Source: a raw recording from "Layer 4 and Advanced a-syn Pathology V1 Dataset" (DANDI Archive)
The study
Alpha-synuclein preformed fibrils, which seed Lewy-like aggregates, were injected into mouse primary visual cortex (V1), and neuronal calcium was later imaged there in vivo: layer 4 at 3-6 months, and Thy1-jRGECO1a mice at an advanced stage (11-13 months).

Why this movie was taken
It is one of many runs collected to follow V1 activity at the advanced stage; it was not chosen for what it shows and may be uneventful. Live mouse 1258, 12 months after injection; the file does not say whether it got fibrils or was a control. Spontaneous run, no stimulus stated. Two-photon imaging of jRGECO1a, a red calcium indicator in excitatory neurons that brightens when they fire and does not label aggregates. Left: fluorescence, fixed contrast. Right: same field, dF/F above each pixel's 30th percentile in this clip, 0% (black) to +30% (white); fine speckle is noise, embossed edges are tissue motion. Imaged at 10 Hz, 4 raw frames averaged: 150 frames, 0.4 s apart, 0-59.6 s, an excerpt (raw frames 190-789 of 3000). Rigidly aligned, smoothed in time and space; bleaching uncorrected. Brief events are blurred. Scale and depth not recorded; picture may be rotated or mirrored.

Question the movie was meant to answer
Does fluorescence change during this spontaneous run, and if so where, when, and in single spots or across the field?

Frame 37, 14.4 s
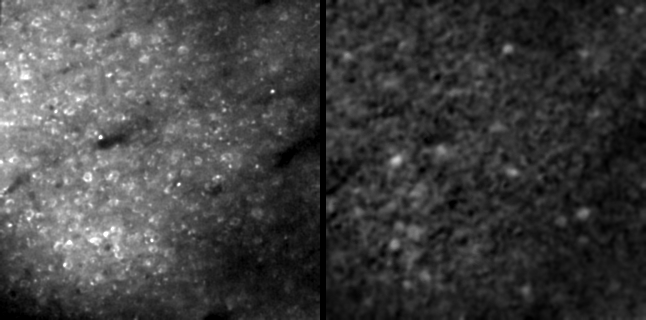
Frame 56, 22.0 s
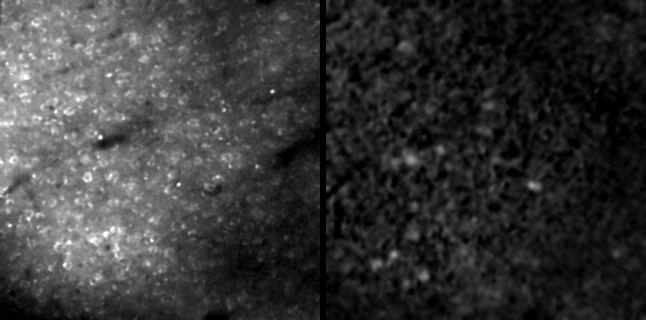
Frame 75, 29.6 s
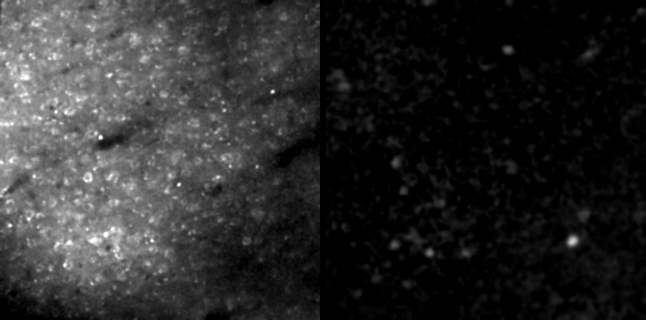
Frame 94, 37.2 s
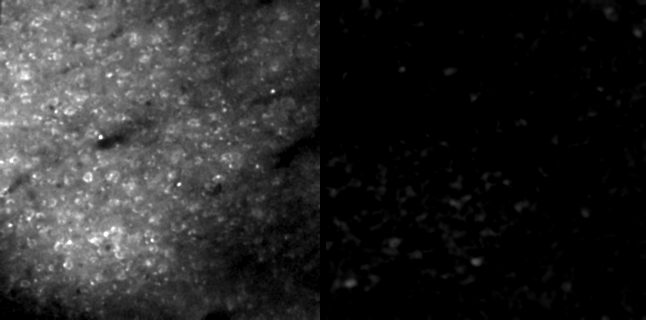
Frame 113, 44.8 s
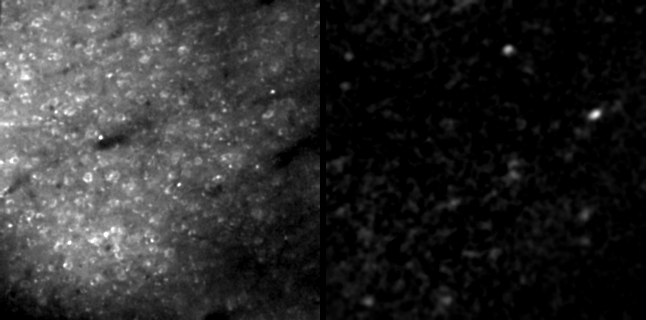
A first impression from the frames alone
Many somata brighten together while the diffuse background collapses. Seen: at 32.0 s a cluster of soma-sized spots is lit in the upper tissue and a few more in mid-field, while the rest of the dF/F field is black. By 34.0 s almost nothing remains. My notes counted about three dozen spots, most with no other comparable transient, and found that in the upper tissue many more cells gained than lost signal. Known: V1 neuropil usually follows shared drive, so somata rising as the background falls is the unexpected sign. Inference: a coordinated burst, perhaps with movement or an arousal change. Alternatives: a focus shift that brings another set of somata into plane, or a loss of out-of-focus haze. The 0% display floor hides how far the background falls.

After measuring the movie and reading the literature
Brief dimming with some cells brightening, cause unresolved
For about three seconds most of the picture of an ageing mouse's visual cortex dimmed while a few dozen cell-sized spots brightened and about as many faded, which a slight shift of the tissue or a short burst of nerve-cell activity could explain about equally well.

The tests that would decide the cause, a z-stack, a calcium-insensitive channel, the 10 Hz frames and behaviour records, could not be run, and one available test came out against a purely neural reading.

What is seen: at about 31.6 s (frame 80) a set of cell-sized spots brightens, peaks again at frame 83 and has largely gone by frame 86. The diffuse signal drops in a fast step, about 10% over the whole field and 14% in the lower half, and recovers over about 2 s. The right panel's zero floor turns this into blackness and leaves only the strongest spots visible.

How many: 26 of 425 spots rise more than 4% if the event image helps choose them, 15 of 426 if it does not, and then 14 fall by as much. Other windows treated the same way give 2-28 risers, so the number is not unusual; the shared timing and the number of losses are. The strongest changes, beyond 8%, are all gains, six spots.

The supposed opposition of cells and background is mostly a mixture of places and times. In the upper left, background and cells rise together in both pulses and the background falls afterwards; the lower field falls throughout. Only some mid-field and right-hand spots brighten within a falling surround.

Why displacement is a serious rival: non-rising cells also match their baseline image less well, 0.979 against 0.985-0.987, with the lowest values at frames 83-84. A lateral shift of a fraction of a pixel coincides. The balance of gains and losses resembles a focus-type excursion in the same mouse. Realigning the frames changes little, so lateral shift alone is not enough; axial shift cannot be corrected.

Why calcium remains as likely: the strong risers I inspected keep their outlines and fill as whole rings; they follow two pulses shared with local background while falling spots do not; the structural change is mild, and it has mostly recovered while the field is still dim. The line's fast decay fits (PMC6181368), and published arousal effects in V1 rise then fall (PMC5883328). That this animal was aroused or moved is untested.

I put calcium and displacement about level as the main cause of the spots, probably acting together. The combined event did not recur in five other movies, by a criterion set afterwards. No paper from this dataset was found. Nothing links it to fibrils: the mouse's group is unknown and it happened once. The nearest opened papers already cover z-motion (PMC7318612) and arousal effects in V1, so little is left as new.

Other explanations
1. Axial/tissue displacement as main cause of the spots (about 45%; as a contributor, likely). For: balanced gains and losses, decorrelation of non-rising patches, xy shift, fast step, usually quiet risers, profile like rec_16238710 f33-36. Against: decorrelation is smaller than in that movie's excursions (0.976 against 0.935 and 0.958) and within what rec_16238438 and rec_16238623 show routinely (0.957-0.973); shapes of the checked cells are kept; the field is still dim at f85-88 when patch match is 0.983-0.984, so the dimming outlasts most of the structural change.
2. Vessel dilation/absorption as main cause of the dimming (about 15%). For: thresholded central-vessel area peaks at f85 (449 against about 385 px); fine structure loses up to about 9% gain. Against: step within about 0.4 s; area measure depends on nearby brightness; absorption cannot brighten selected cells.
3. Display floor, 30th-percentile baseline and early-clip bleaching: explain why the panel looks black and why risers stand out, but not the reversible raw drop (below 5% for the whole event).
4. Fibril-driven hypersynchrony (below 5%): group unknown, one event, untestable here.

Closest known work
All were opened only at passages. Nearest on the artefact side, PMC7318612: z-motion of several microns in behaving mice changes fluorescence in mouse V1, strongly in boutons, relatively little in larger structures. Same: intensity changes from displacement in V1. Differs: synapses, reference volume available.
Nearest on the neural side, PMC5883328: arousal in mouse V1 gives depolarization then hyperpolarization. Same: rise then fall. Differs: widefield voltage, behaviour measured, no single cells.
PMC8643497: fibril-seeded mice, S1 two-photon calcium, more activity and correlation during whisking; different area, injection site and group comparison.
PMC12119086: activity-independent GFP changes linked to locomotion and vessels, about 1% average at locomotion onset in V1 L2/3, far below this drop.
PMC5519560: V1 neuropil coherent over at least 200 um, not the linear sum of nearby cells.
PMC11888233: locomotion-modulated V1 cells cluster in modules.
PMC6181368: indicator kinetics and lysosomal accumulation.
Left as new: only that one such combined event is seen in this recording; no new mechanism is shown.

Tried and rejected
Gain/loss asymmetry as evidence against focus: used at first (9 up against 3 down beyond 5%), then dropped. Without event selection counts balance at 4%, and focus-like windows elsewhere can lean either way (rec_16238623 f132-134: 41 up/23 down; rec_16238710 f12-14: 68/76). rec_16238623 f133 also had 10 rising and 2 falling.
Depth reference from the other 12-month movie of this mouse: broad vessels suggest overlap near (80, 28) px, but fine structure does not match (best about 0.2).
Vessel area: noisy, threshold-dependent.
Bright puncta as calcium-blind reference: median contrast 0.97 in f82-84 and 0.92-0.93 in f85-86; not provably calcium-blind.
Excerpting and processing: 4-frame averaging and 1-2-1 smoothing blur kinetics and can mix motion into shape; undoing the temporal smoothing keeps the fast step (0.985 to 0.884). Sub-pixel realignment left the counts nearly unchanged, so residual xy shift alone is not the cause. Rigid alignment cannot correct axial shift. The 30th-percentile baseline and 0% floor shape the look of the right panel, not the raw-panel measures. Early-clip decline was handled with a 61-frame running median.

